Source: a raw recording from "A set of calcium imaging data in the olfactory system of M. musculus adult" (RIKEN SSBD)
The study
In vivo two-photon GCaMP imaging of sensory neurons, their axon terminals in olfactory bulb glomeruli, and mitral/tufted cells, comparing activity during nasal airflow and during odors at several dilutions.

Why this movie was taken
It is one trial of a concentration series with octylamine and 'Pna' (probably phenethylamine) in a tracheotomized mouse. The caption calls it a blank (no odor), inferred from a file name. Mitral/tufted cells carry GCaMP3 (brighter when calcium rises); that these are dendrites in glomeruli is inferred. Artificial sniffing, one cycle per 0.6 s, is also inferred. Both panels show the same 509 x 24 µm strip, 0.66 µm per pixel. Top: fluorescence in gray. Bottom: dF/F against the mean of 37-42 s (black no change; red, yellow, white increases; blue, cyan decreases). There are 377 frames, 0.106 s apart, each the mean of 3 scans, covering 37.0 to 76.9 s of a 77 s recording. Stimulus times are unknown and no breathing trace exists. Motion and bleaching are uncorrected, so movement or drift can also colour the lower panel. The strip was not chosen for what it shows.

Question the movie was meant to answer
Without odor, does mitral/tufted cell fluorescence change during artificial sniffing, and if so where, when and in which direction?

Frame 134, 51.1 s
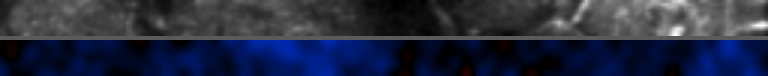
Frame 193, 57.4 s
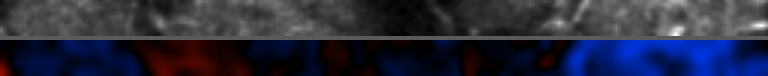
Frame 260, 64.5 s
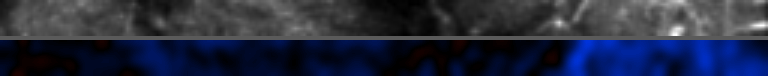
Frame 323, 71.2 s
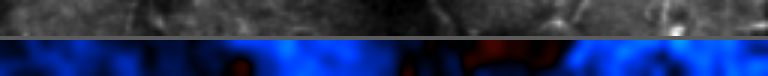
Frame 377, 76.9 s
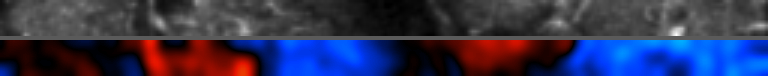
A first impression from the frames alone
The patch least coupled to sniffing gains signal when sniffing ends. Seen: the dim patch swings only 2-3% with the sniff cycle and stays near reference in the delivery window, then rises from about 70.9 s to about 20% by 73 s and holds. The rise is strongest inside the patch and stops at the border where the brightest patch is deeply depressed. Inference: this glomerulus may be tonically held down by inhibition recruited by airflow-driven neighbours and released when they fall silent, which would give it low fluorescence and little sniff coupling. It rises over 1-2 s, slower than the 0.3 s fall of its neighbours, which suits release better than a direct airflow-off response.

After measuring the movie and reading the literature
Dim glomerulus brightens slowly when sniffing stops
In one mouse, a dim, glomerulus-like patch of output-neuron dendrites that barely follows the sniff rhythm brightened over a few seconds in 5 of 5 recordings when artificial sniffing appeared to stop; the cause is untested, and in 3 of 3 recordings where the test was possible, silence of its bright neighbour was not enough to cause it.

What could not be tested comes first: there is no flow trace, red reference, sensory-axon recording, drug or second mouse. The cause is therefore inference.

The movie shows a strip of mitral/tufted dendrites during artificial sniffing without odor. Near 70 s the 0.6 s rhythm disappears, which I take as the end of airflow. The patch left of the gap then falls in 5 of 5 trials. The dim patch does the opposite.

The rise is real in the pixels. In the blank it begins at 70.6 s, has a time constant of 1.5 s and reaches 34% in the gray panel, or 14% (18% in the core) in the dF/F panel, which keeps the detector offset. All five trials, all from this patch, show it, and in each the step exceeds every other step during sniffing. In-plane movement is at most 0.15 pixel during the rise, and the texture is scaled rather than replaced. Small landmarks nearby also gain 4-14% in most trials, so some focus or background change is not excluded.

Three results cut against the first reading. Weak sniff coupling is true, even weaker than stated, but does not mark the risers: midL follows sniffing and rises in 5 of 5, more than the dim patch in 4 of 5. The dim rise starts after the neighbour's fall in 4 of 5 trials but not in the fifth. And the bright neighbour is not the trigger. In 3 of 3 phenethylamine ('Pna') trials it was already depressed by 22-35% during continued sniffing while the dim patch stayed near reference; at the stop it hardly changed, yet the dim patch rose as usual. Strong odor drive of the neighbours also gave no clear dip in the patch.

The best account is that this patch is less active during rhythmic airflow than without it and recovers slowly. Inhibition recruited across the bulb leads at about 40%. Rebound or returning ongoing activity, a change in sensory axons, and a focus or vascular artefact remain.

Nearest opened paper: clean-air inhalation phasically suppresses some tufted and a few mitral cells (PMC6597857). Airflow ON/OFF recordings in tracheotomized rats mainly describe cells activated by flow (PMC3027679). What is left as new is a slow rise at flow stop in a patch without sniff-locked signal, in one patch of one mouse. The likely source paper (Iwata 2017) could not be opened and may plot it. Imaging axons across a flow stop with a red reference, then blocking GABA receptors, would decide.

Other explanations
A. Field-wide airflow-driven inhibition lifting: about 40%. For: slow rise, multiplicative scaling, neighbours fall at the stop. Against: odor drives neighbours strongly in 3 of 3 Pna trials without a clear dip here (raw +8 to +15%; minus the strip below -5 to -6%; sign depends on subtraction weight); a patch at its floor could hide a dip. Onset does not trail the neighbour's fall in 1 of 5.
B. Rebound, intrinsic bursting or returning ongoing activity: about 27%. For: slow tau, fluctuating plateau. Against: no decay by 76.9 s, though only 7 s are seen.
C. Sensory-axon change at flow stop (this receptor's input or presynaptic inhibition): about 13%. The slow rise disfavors but does not exclude it; untestable here.
D. Centrifugal or arousal change: about 5%. Late correlation of dim with midL has no consistent sign (-0.53 to +0.19).
E. Axial shift, haemodynamics or scatter: about 15%. Against; the strip below rises little. For: small sharp landmarks also rise 4-14% in most trials (spot x474 5 of 5, strand x440 5 of 5), and no red reference exists.

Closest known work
Nearest opened: PMC6597857 (opened in passages). Clean-air inhalation alone phasically suppresses 21 of 231 superficial tufted and 2 of 89 mitral cells in mice. Same: mitral/tufted calcium lowered by odorless inhalation. Left as new: a sustained, not sniff-locked low state with a slow rise when flow stops, in a glomerulus-like patch.
PMC3027679 (opened in passages): tracheotomized rats, deodorized airflow OFF/ON; 33 of 45 cells insensitive, 12 sensitive; most sensitive cells silent when OFF and synchronized when ON; 3 only changed rate. Same manipulation; spikes; the passages read report no class that gains activity at OFF.
PMC13116878 (opened in passages): nostril plugging lowers basal glomerular calcium after 40-80 min; awake, opposite group direction; cites Iwata 2017 for airflow responses in about 50% of axon glomeruli and mitral dendrites of 80%.
PMC8578712 (opened in passages): odor suppression of mitral/tufted glomeruli persists under GABA-B block, becomes a slow tonic increase under glutamate block; supports feed-forward inhibition; odor, not airflow.
PMC6474342 and PMC5830510: tried, not in the open collection.

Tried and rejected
Could processing make it? dF/F against 37-42 s cannot: the rise is in the gray panel too. Averaging 3 scans (0.106 s) and smoothing cannot create a tau above 1 s. The gray black level does inflate percentages (34% versus 14% in the dF/F panel, blank). The fixed projection plane cannot exclude axial movement. The excerpt ends 7 s after the stop and starts at 37 s, so rebound and the state before sniffing are hidden.
In-plane movement: rejected, a check. Duplicates and saturation: rejected, a check.
Odor-time rise of the patch (+8 to +18%, 4 of 4 odor trials): not its own response, since the strip below rises more (+28 to +54%).
Odor-time dip after subtraction: sign depends on weight, no claim.
Bright-neighbour trigger: contradicted, 3 of 3. Common drive of dim and midL: not consistent.
Earlier boxes in checks did not correct for trial offsets of 2-10 px; a check does, and the conclusions hold.

